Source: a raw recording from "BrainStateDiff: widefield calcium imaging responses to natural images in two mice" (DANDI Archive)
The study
Two three-month-old mice viewed 78 natural images, 80 trials of each, during widefield calcium imaging at about 42 frames per second. The data were released for modelling single-trial responses to images together with the ongoing activity before them.

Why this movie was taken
It is one of several clips assembled from randomly chosen trials, not selected for what they show. It is from mouse1, a male; genotype, indicator and brain area are not stated. The signal is population activity, without single cells. Left panel: one trial. Right panel: mean of 7 other trials of the same image in this mouse, same field and scale. Brightness is change from each trial's pre-image baseline; the linear scale runs from -0.043 (black) to +0.115 (white), so zero is a dark grey. Six 0.67 s trials (20 frames before the image, 8 from onset, 0.024 s apart) are joined out of recording order. Images appear at 0.48, 1.15, 1.82, 2.50, 3.17 and 3.84 s (nos. 23, 67, 22, 62, 4, 38); cuts at 0.67, 1.34, 2.02, 2.69 and 3.36 s are not biology. Only about 0.19 s follows each onset. The stored signal is preprocessed, trimmed and enlarged; spatial scale is unknown and orientation may be rotated or mirrored.

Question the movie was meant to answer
Does activity change after image onset, where and how soon, and how does a single trial compare with the mean of other trials, before and after the image?

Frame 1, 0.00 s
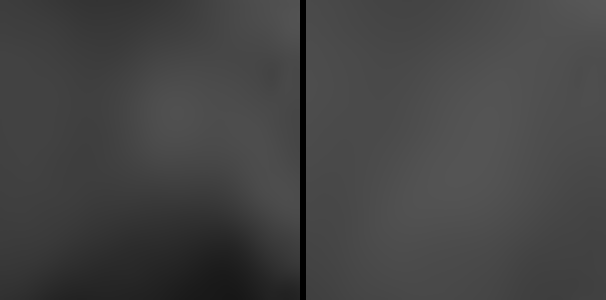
The system is a mouse brain surface, probably cortex, where each patch of signal pools the calcium of many neurons. When neurons spike, voltage-gated channels admit calcium, which binds the indicator and changes its fluorescence, and slower clearance smooths the result over tens to hundreds of milliseconds. Dendrites and axons contribute too, so a patch reports local input as well as output. In other work on mouse visual cortex, a visual stimulus travels from retina through thalamus to cortex within several tens of milliseconds, and lands on activity that never stops, shaped by arousal, movement and recurrent circuits. The experiment asks how far the image's response stands out from that background.

The image is still 0.48 s away, so the tissue is showing ongoing activity only. In the single trial, one broad territory sits well below its own pre-image baseline, to about -0.03, while neighbouring tissue is near or slightly above zero. That population is probably in a quiet phase of a spontaneous fluctuation, though residual blood-flow signal could contribute. The seven-trial mean stays nearly uniform, just above zero, and lacks this trough, as expected if such fluctuations are not locked to the coming image and cancel when averaged.

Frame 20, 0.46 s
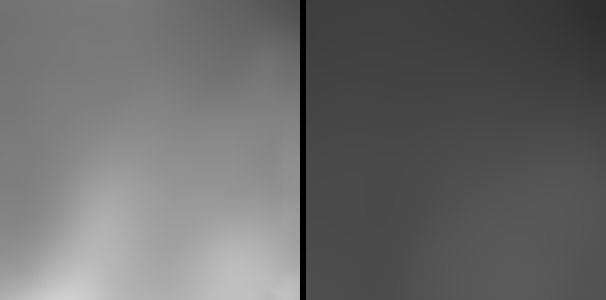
The cortical population swings from quiet to strongly active before any image appears, in two steps, so this surge is spontaneous. The low territory first sinks further, touching the scale floor (-0.043 or below) by 0.14 s and bottoming at 0.19 s, when the quiet phase covers nearly the whole field. The same territory leads the rebound, to about +0.03 by 0.29 s, then slips back toward +0.015 at 0.36 s before a second, larger climb. By 0.46 s nearly all the tissue is above baseline, with two strongest patches there near +0.075. Many neurons probably fire together through shared recurrent or thalamic drive, perhaps with a change in arousal or movement, which was not measured. The first rebound gains more than 0.07 in 0.1 s, which is fast for blood flow alone.

Because the baseline averages this whole wait, surge included, the early trough partly reflects the later rise.

The seven-trial mean drifts by only about 0.01 to 0.02, so the surge is not a consistent anticipatory response. The coming image will meet an already excited cortex, and any continued rise cannot automatically be credited to it.

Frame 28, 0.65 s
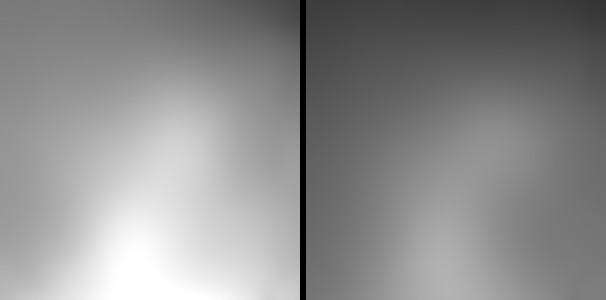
The cortical population now responds to the image with a focal wave, on top of a surge that has just begun to ebb. The surge's two patches crest around onset and have lost about 0.01 by 0.50 s, with most tissue easing slightly too. In the mean of other trials, a focus emerges by 0.53 s, about 0.05 s after onset, and climbs from about +0.01 to +0.07 by 0.60 s. The single trial lights up the same place, between its two earlier spontaneous patches, and reaches the scale ceiling (+0.115 or above). That shared site and timing, after the surge had turned, argue for an evoked response rather than a mere continuation.

Activity then extends from the focus into a second lobe, clear in both panels by 0.62 s. Thalamic input probably drives the first focus, with horizontal or inter-areal connections recruiting the lobe; the areas are unidentified, and different latencies across one visual map could look similar.

The mean has stopped rising by 0.65 s. The single trial was already near +0.06 at the focus, so its greater height may largely be prior excitation plus a similar increment, though saturation hides the true gain.

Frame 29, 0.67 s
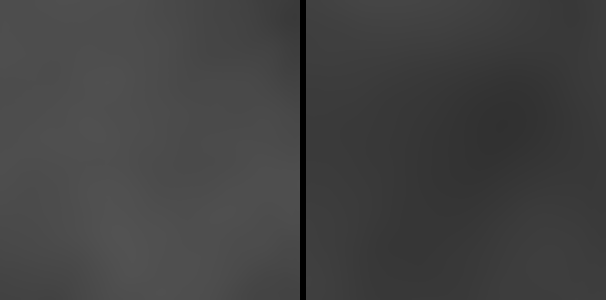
The cortical population is now in a different trial, about 0.48 s before image no. 67, and shows only weak ongoing activity. The drop from the strong response is the cut between trials, so it says nothing about how fast neurons stop firing or calcium clears; the decay of the first response was not recorded here.

In this single trial most of the tissue lies within about 0.01 of its pre-image baseline, mostly slightly above it, without the broad trough that opened the first trial. The same cortex therefore starts two trials in different states, consistent with spontaneous fluctuations that are not locked to the image.

The seven-trial mean is slightly below baseline, lowest at about -0.01 in a band that roughly overlaps the territory image no. 23 excited. This could be chance left over from averaging few trials, since responsive cortex may also fluctuate most, or a slow recovery from earlier stimulation; one frame cannot separate these.

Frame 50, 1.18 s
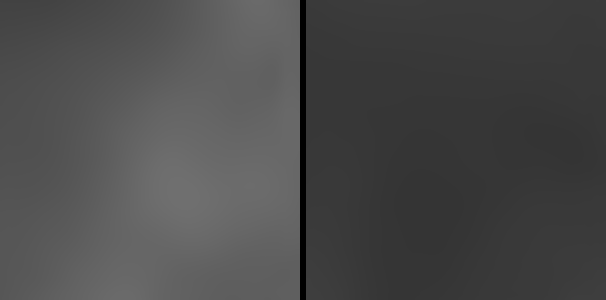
The cortical population again becomes active on its own before the image arrives. After staying within about 0.01 of baseline for most of the wait, and slightly below it at 1.01 s, much of the tissue climbs to about +0.01 to +0.02 by 1.10 s, still 0.05 s before onset, with the strongest patch at one corner of the field. By 1.18 s activity reaches roughly +0.025 in a broad central territory and at two edges, while one side lags. Shared recurrent or thalamic drive is again likely. This surge is only about a third as strong as the first trial's.

At 1.18 s the image has been on for only about 0.03 s, sooner than the first trial's response appeared, and the seven-trial mean sits near -0.01 without a focus. No evoked response is evident yet.

The mean's earlier dip vanished within 0.1 s, which favours residual fluctuation over slow recovery from earlier stimulation.

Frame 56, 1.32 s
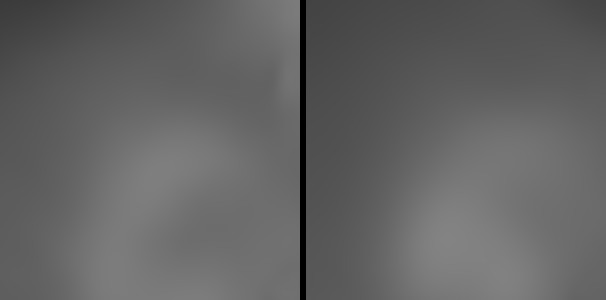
The cortical population responds to image no. 67 with a brief focal wave that is already fading at 1.32 s. In the mean, a focus appears faintly at one edge of the field by 1.20 s, about 0.05 s after onset, repeating the first trial's latency. The single trial brightens at the same place by 1.22 s, so this is probably visually evoked input rather than more of the surge.

Both peak near 1.25 to 1.27 s, at about +0.07 in the single trial and +0.055 in the mean. The single trial started about 0.03 higher but gained no more, perhaps slightly less, so prior excitation did not visibly amplify its response.

Activity then extends inward and weakens at its source, to about +0.03 in both panels, leaving an arc around a weaker pocket in the single trial. Later recruitment of neighbouring circuits, with inhibition or adaptation curbing the first neurons, could explain this; the fall is fast for calcium clearance, so preprocessing may sharpen it. One corner brightens only in the single trial, probably ongoing activity.

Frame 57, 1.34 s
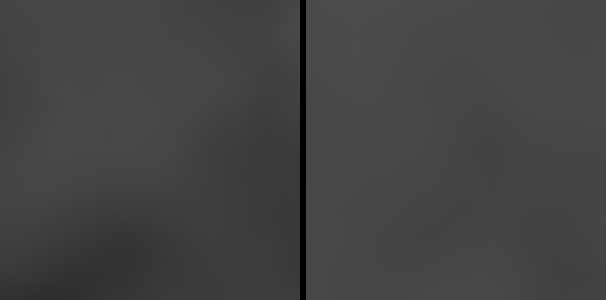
The cortical population is now in a third trial, 0.48 s before image no. 22, and shows weak ongoing activity. The collapse of the response to image no. 67 is the cut between trials, so the end of that response was not recorded here.

In this single trial most tissue lies within about 0.01 of baseline, but one patch at the edge of the field sits near -0.015. It partly overlaps cortex that image no. 67 had excited. Its neurons are probably in a mild local lull, much shallower than the trough that opened the first trial. Because the baseline comes from this same pre-image period, the low value could also mean that the patch becomes more active before onset.

The seven-trial mean is almost uniform at zero or just above, without the patch, so the lull is probably specific to this trial. The mean also lacks the dip that opened the second trial, which further weakens slow recovery from earlier stimulation as a general explanation.

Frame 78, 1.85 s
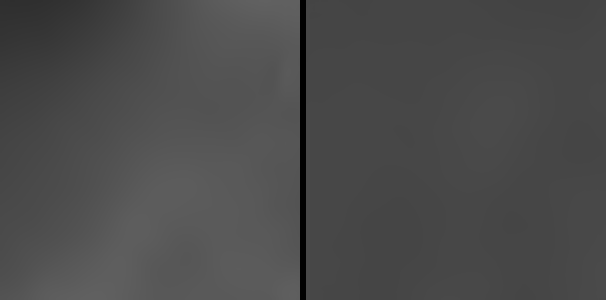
The cortical population passes through a spontaneous burst before image no. 22, then becomes active again around its onset. The quiet patch first spreads and deepens to about -0.02 by 1.44 s, then returns to baseline by 1.58 s. By 1.68 s it leads the rise, at about +0.025 to +0.03. As in the first trial, the most suppressed cortex becomes the most active, so its early low value partly reflects the later rise included in the baseline.

Activity drops to near zero across most tissue by 1.78 s, except at the opposite edge, while one corner falls below baseline. Probably recurrent excitation and then inhibition shape this cycle, though preprocessing may sharpen the fall.

By 1.85 s much of the field is back near +0.015. The image has been on for only 0.03 s, and the mean, within about 0.005 of zero throughout, shows no focus, so this second rise is probably also ongoing activity.

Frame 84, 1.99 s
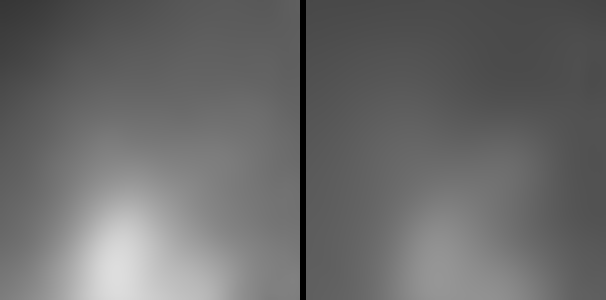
The cortical population now responds to image no. 22 with a focal wave, strongest at one edge of the field. The single trial hints at this focus by 1.87 s, but the mean shows it clearly only at 1.90 s, about 0.07 s after onset. That is roughly one frame later than for the earlier images, too small a gap to call a different latency. The shared site again points to visually evoked input, probably thalamic.

In both panels a main focus and an adjoining lobe rise almost together, perhaps because the image drives separate parts of a visual map. The mean peaks near +0.055 at 1.94 to 1.97 s and starts to fade, while a weaker arm persists toward the interior. The single trial's main focus reaches about +0.09 and holds to 1.99 s, though its lobe weakens slightly.

The single trial started only about 0.015 higher, so it gained more than the mean. Its own second spontaneous rise was already climbing at onset, so continued ongoing activity may supply part of the extra gain; higher local excitability, or timing differences blurring the mean, are alternatives. The far corner stays below baseline, so the response is not global.

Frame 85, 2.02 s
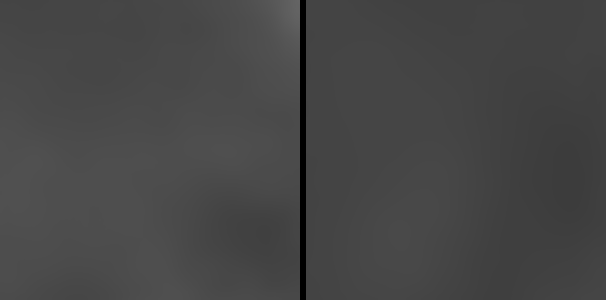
The cortical population is now in a fourth trial, 0.48 s before image no. 62, and shows weak ongoing activity. The loss of the response to image no. 22 is the cut between trials. Its single-trial focus was still near its peak in the last recorded frame, so its decay was never seen.

In this single trial most tissue sits within about 0.01 of baseline, mostly slightly above it. One corner, away from the cortex that image no. 22 excited, reaches roughly +0.02. Its neurons are probably in a small local burst, or in the tail of an earlier one; because the baseline covers this same period, activity there may simply fall later.

The seven-trial mean is flat near zero, with a faint low near -0.005 to -0.01 toward one side and no corner patch, so the burst is probably specific to this trial. Of the four trial starts so far, only the first shows a deep, broad trough, so pre-image state varies from trial to trial.

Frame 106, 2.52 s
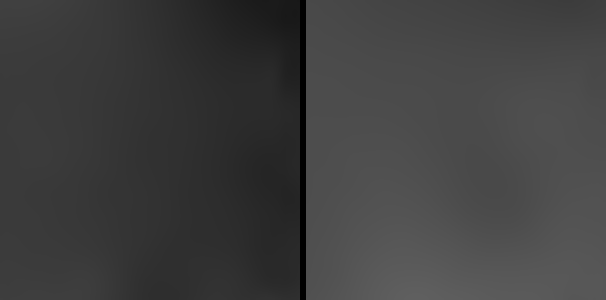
The cortical population slides into a quiet phase just before image no. 62, whereas the earlier single trials entered onset at or above baseline. Most tissue stays slightly above baseline until about 2.26 s, then sinks to about -0.01 by 2.52 s. The corner that began highest falls furthest, to about -0.025, so its early patch looks high partly because the baseline includes this later decline. Recurrent excitation probably wanes here, or inhibition grows; a shift in arousal is also possible.

The seven-trial mean swings the other way: one side dips to about -0.017 at 2.18 s, climbs to about +0.013 by 2.35 s, then partly fades. This is larger than its pre-image drift in the earlier trials. One or two strong bursts among seven trials could produce it, and its absence here argues against reliable anticipation.

The image has been on for only about 0.02 s, and neither panel shows an evoked focus. The coming response will start from suppressed cortex, testing how prior state matters.

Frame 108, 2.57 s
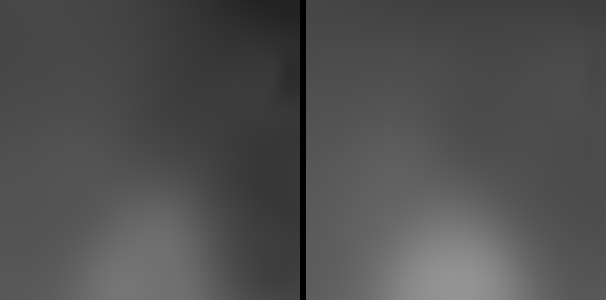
The cortical population starts responding to image no. 62 despite its quiet state. In the mean, a focus appears at one edge of the field by 2.54 s, about 0.05 s after onset, matching the latency for the first two images. The single trial begins to rise at nearly the same place in that frame, and its focus is clear by 2.57 s, so visually evoked input, probably thalamic, reaches cortex on a similar schedule.

The single trial's focus reaches only about +0.03, against +0.05 in the mean. But it started near -0.013, while the mean started near +0.012, so both gained about 0.04. So far the evoked input seems to add to the prior state: the quiet phase lowers the level reached without clearly blocking the response. The peak may still be ahead.

Tissue around the single-trial focus also climbs by roughly 0.01 to 0.02, perhaps from the lull lifting or from lateral spread. Even the most suppressed corner begins to lift, from about -0.027 to -0.02.

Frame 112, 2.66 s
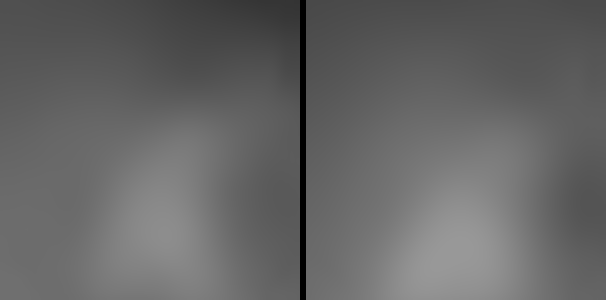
The cortical population completes an evoked response to image no. 62 of nearly normal size despite starting from a quiet state. The single trial's focus peaks near +0.045 at about 2.62 s, 0.12 s after onset, against about +0.065 in the mean at 2.59 to 2.62 s. From their different starting levels, both gained roughly 0.055, which supports the additive reading: the lull lowered the level reached more than the increment. One trial cannot prove this.

The active region then moves inward in both panels. Activity weakens at the edge where it began, most clearly in the single trial, while an arm reaches the interior by 2.64 to 2.66 s. As with image no. 67, probably later circuits are recruited while inhibition or adaptation curbs the first neurons. The mean has faded to about +0.05, but the single trial's focus holds near +0.043.

The suppressed flank and corner also climb by 0.01 to 0.02. The mean's surround rises less, so both a broad evoked component and recovery from the lull probably contribute.

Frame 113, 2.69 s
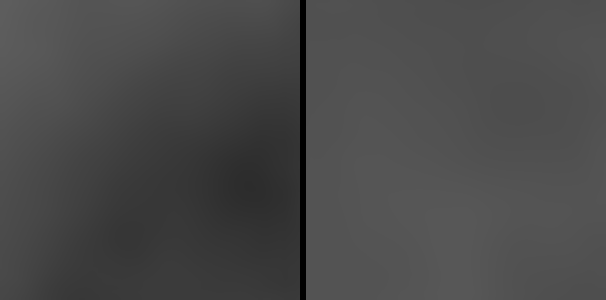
The cortical population is now in a fifth trial, 0.48 s before image no. 4, and a broad territory is in a quiet phase. The abrupt loss of the response to image no. 62 is the cut between trials, so its decay was not recorded.

In this single trial, much of the territory that image no. 62 had excited sits near -0.01, and its flank reaches about -0.017, while the opposite corner is near +0.01. This is the second trial to open with a broad trough, about half as deep as the first trial's. Its neurons are probably in a shared lull of recurrent or thalamic drive, though the baseline covers this same period, so the low value may partly reflect stronger activity later, as in the first and third trials.

The seven-trial mean is nearly uniform, about +0.003 to +0.01, without the trough. The lull is therefore probably specific to this trial, not a consistent state before this image.

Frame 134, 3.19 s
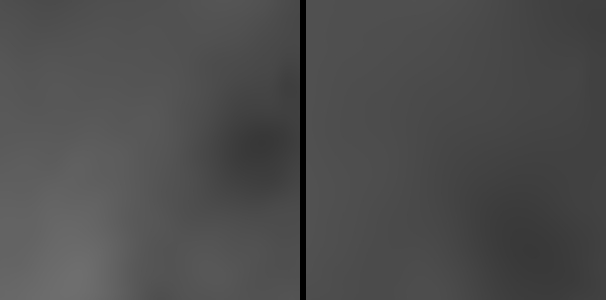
The cortical population leaves its lull and passes through patchy, shifting ongoing activity before image no. 4. The trough first deepens at one edge to about -0.023 by 2.81 s, then lifts. By 2.93 s a patch beside the original trough's low point reaches roughly +0.015, and by 3.05 s the flank that began highest has sunk to about -0.013. The deepest pocket then becomes the strongest patch, near +0.028 by 3.10 s, again a swing from low to high as in the first and third trials. Probably local excitation and inhibition alternate as shared drive shifts across the tissue.

By 3.19 s activity is broader, but cortex near the original low point has dropped back to about -0.01. The image has been on for only about 0.02 s, so this is probably not evoked. The mean sinks to about -0.008 by 3.00 s, then partly recovers, leaving a pocket near -0.01 that predates onset. Neither panel shows an evoked focus, so the response will meet unevenly excitable cortex.

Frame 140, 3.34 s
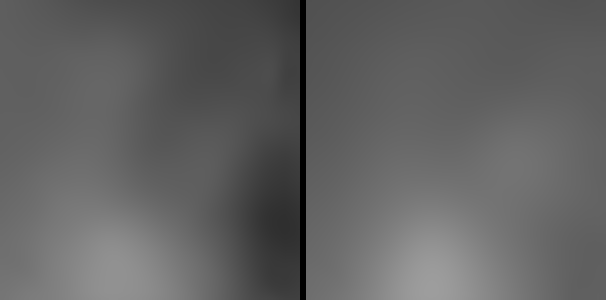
The cortical population responds to image no. 4 with a focal wave, while ongoing activity decides how high each part climbs. At 0.05 s after onset the mean shows a faint focus at one edge, but the single trial is dipping across most of the field, its pocket near -0.024. One frame later the single trial's focus appears at nearly the same place, reaching about +0.065 at 3.26 s, against about +0.06 in the mean at 3.29 s. It started nearly 0.02 higher, so it gained slightly less, about 0.045 against 0.055. The dip could hide the first evoked rise.

The mean also gains a weaker second lobe, near +0.03 by 3.31 s. The single trial gains only about 0.012 there from its level just before onset, roughly half the mean's 0.026. Counted from the dip its climb matches, but that counts recovery as response. So the lobe fits an additive reading only if the ongoing dip carries on and subtracts from it. Thalamic or inter-areal input could drive the lobe.

The single-trial focus fades to about +0.047 by 3.34 s, while the mean falls less, probably because differing trial timings blur it. The quiet pocket persists along the edge, so the response does not erase ongoing suppression.

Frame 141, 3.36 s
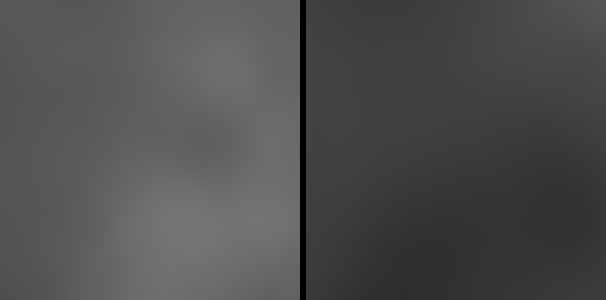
The cortical population is now in a sixth trial, 0.48 s before image no. 38, and shows broadly elevated ongoing activity. The loss of the focal response to image no. 4 is the cut between trials, so its decay was not recorded.

In this single trial nearly all tissue sits above its pre-image baseline, with patches near +0.025 to +0.03 around a weaker pocket near +0.015. Its neurons are probably in a shared active phase, the highest opening of the six relative to each trial's own baseline; absolute levels cannot be compared between trials. Because the baseline covers this same period, activity must fall below these levels later in the wait.

The seven-trial mean is the reverse, mostly just below zero and lowest near -0.015 where image no. 4 evoked its main focus. A similar dip opened the second trial's mean, so responsive cortex may simply fluctuate most. Slow recovery from preceding stimulation stays possible, but four of the six means lacked a clear dip of this kind.

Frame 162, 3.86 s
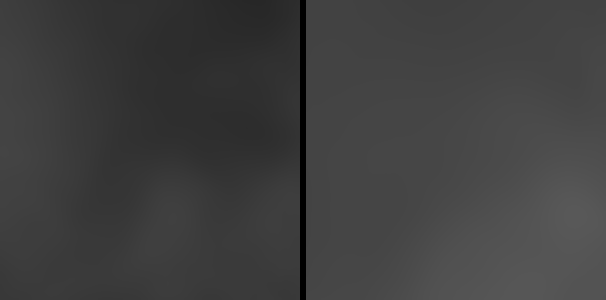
The cortical population falls out of its active phase into a quiet one before image no. 38. The fall is fastest early: most tissue drops from about +0.015 to +0.03 to within about 0.008 of baseline by 3.53 s. The decline then slows and becomes patchy, with the lull shifting from the territory usually driven by images to a central band near -0.017 by 3.79 s, then across the interior and one corner by 3.86 s. Waning recurrent excitation or a shift in arousal probably drives this, and an active phase inside the baseline makes later levels look lower.

The seven-trial mean moves oppositely. Its dip in responsive cortex lifts by 3.60 s, leaving a patch near +0.01 from 3.70 s. This patch sits beside, not on, the edge cortex where evoked foci have formed, and it predates onset, so at 0.02 s after onset it is not evidence of a response. Residual fluctuation remains likely, though recovery from earlier stimulation is not excluded. The single trial is about 0.015 lower across this cortex, so the additive reading predicts a similar gain to a lower peak.

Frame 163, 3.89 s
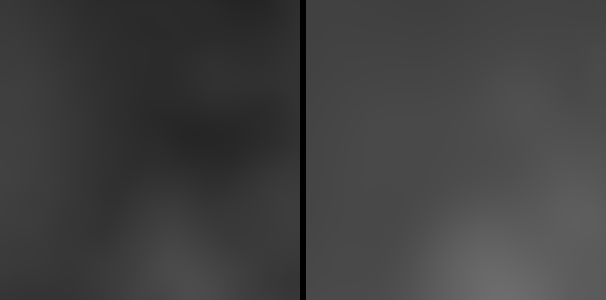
The cortical population begins responding to image no. 38 while the surrounding lull persists. In the mean, a focus forms at one edge of the field about 0.05 s after onset, rising from about +0.008 to +0.022 in one frame. The single trial rises at nearly the same place, from about -0.005 to +0.003. This shared site and the familiar latency favour visually evoked input, probably thalamic, over a chance fluctuation.

The evoked focus is centred beside the mean's pre-onset patch, which gains only about 0.003. That supports reading the patch as separate ongoing activity.

The single trial's interior sinks slightly further, to near -0.02, next to its rising focus. Its neurons are probably still following the spontaneous decline, because evoked drive has not spread there. The single trial's gain is smaller so far, but one frame is too early to test the additive reading.

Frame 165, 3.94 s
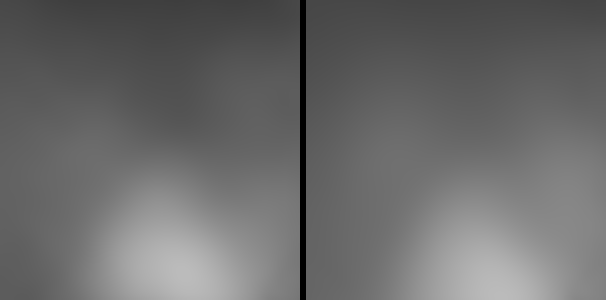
The cortical population's evoked response to image no. 38 rises steeply, and the single trial catches up with the mean despite starting in a lull. From 0.05 to 0.10 s after onset, its focus climbs from about +0.003 to +0.07, while the mean goes from about +0.022 to +0.07. Counted from before onset, the single trial has gained somewhat more so far, but with neither focus yet seen to peak, the additive prediction is still open.

The single trial's interior also rises by about 0.03, against roughly 0.013 in the mean, and tissue far from the focus lifts more in the single trial. The lull is probably ending as the image drive arrives, adding to the evoked response; stronger responsiveness from the quiet state could look the same.

Weaker lobes also rise beside the focus and toward the interior in both panels, probably through thalamic or inter-areal input. One includes the mean's pre-onset patch, now near +0.04, so that cortex is image-driven too, even if its earlier elevation was ongoing activity.

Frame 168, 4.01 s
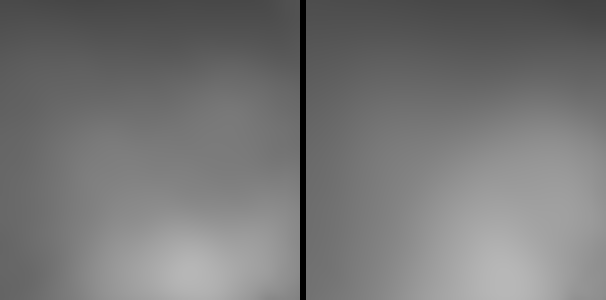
The cortical population's response to image no. 38 passes its peak at the first focus while activity spreads to neighbouring tissue. The single trial stays near +0.073 until about 3.96 s, then eases to roughly +0.07. The mean climbs further, to about +0.083 at 3.96 s (0.12 s after onset), before fading to about +0.07. Measured to the peak, the foci gained roughly 0.08 and 0.075, so the lull left the single trial slightly lower without shrinking its increment.

The spread follows much the same rule. In the mean, a lobe beside the focus grows to about +0.055 and merges with it, and tissue farther inward reaches about +0.045. The single trial reaches only about +0.04 and +0.03 at these places, but it began about 0.015 to 0.02 lower, so both panels gained roughly 0.045. Later recruitment, probably inter-areal or horizontal, therefore also looks roughly additive here rather than blocked by the local lull. The lull's own end may supply part of the single trial's gain, since its interior still rises by about 0.02. The full decay goes unrecorded.

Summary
The mouse brain surface, probably cortex, combines ceaseless ongoing activity with brief image-driven activity, read out as pooled calcium from many neurons. Before onset, single trials moved through lulls and bursts. Trial one went from a deep trough (lowest at 0.19 s) through a two-step rebound to a strong surge (0.46 s), trial four sank into a lull (2.52 s), and trial six fell from an active phase (3.36 to 3.86 s). Shared recurrent or thalamic drive and arousal are probable causes; none was measured. Each trial's baseline averages its own wait, so these are swings around that average, not absolute levels. The seven-trial means stayed flatter because unsynchronised fluctuations largely cancel.

After each of the six images, a focus rose near one edge of the field, first visible in the means about 0.05 to 0.07 s after onset (0.53, 1.20, 1.90, 2.54, about 3.22 and 3.89 s). It usually peaked at roughly 0.10 to 0.15 s, and activity often extended inward or into neighbouring lobes. Thalamic input, then local and inter-areal circuits, probably produce this sequence. Full decay was never recorded.

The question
The movie answers partly. Activity does change after onset, in a focal territory near one edge, within about two or three frames. Foci shared by both panels show this best (0.62, 1.27, 1.94 to 1.97, 2.62, 3.26 to 3.29 and 3.96 s). Before onset, single trials usually fluctuate more than the means, by far in trial one (0.19 to 0.46 s); trial four's mean swings about as much as its single trial. Afterwards they share the approximate site and timing but differ in level, spread and surround (1.32, 3.34, 4.01 s).

The means are not silent beforehand, and trial one saturates at both ends of the scale. Six trials from one mouse, 0.024 s sampling, unknown areas and truncated responses leave exact latency, duration and generality open.

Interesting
1. Evoked input looked roughly, not exactly, additive. For images 62 and 38 the single trial began in a lull yet gained as much as the mean, at the focus and, for 38, in the spreading lobes. From higher starts, images 67 and 4 gained about 0.01 less, and image 22 gained more while a spontaneous rise was under way. In other mice, ongoing and visual activity add in widefield recordings (PMC6510533). Across 36 single trials from both mice in this dataset's clips, only about 0.6 of the single trial's starting difference from the mean survived near the peak, perhaps because ongoing swings revert meanwhile. Confidence is low to moderate. Regress the evoked increment on the level just before onset across all 80 trials per image, using a baseline taken from a separate period.

2. Different images can place the focus differently: image 4's and image 38's foci lie apart, by roughly a fifth of the field in the means, and in both panels (3.34 and 4.01 s). Image content may drive different parts of a visual map. Confidence is moderate for this pair but low as a rule, since mean maps for most images in this mouse are very alike. Compare split-half mean maps and align them with retinotopy.

3. Activity weakened at its source while an arm persisted farther inward (images 67 and 62; 1.32 and 2.66 s). This could reflect inhibition or adaptation with later recruitment, or unequal latencies across areas. Confidence in the pattern is moderate, in the mechanism low. Record longer with faster sensors, then silence interneurons or the source region.

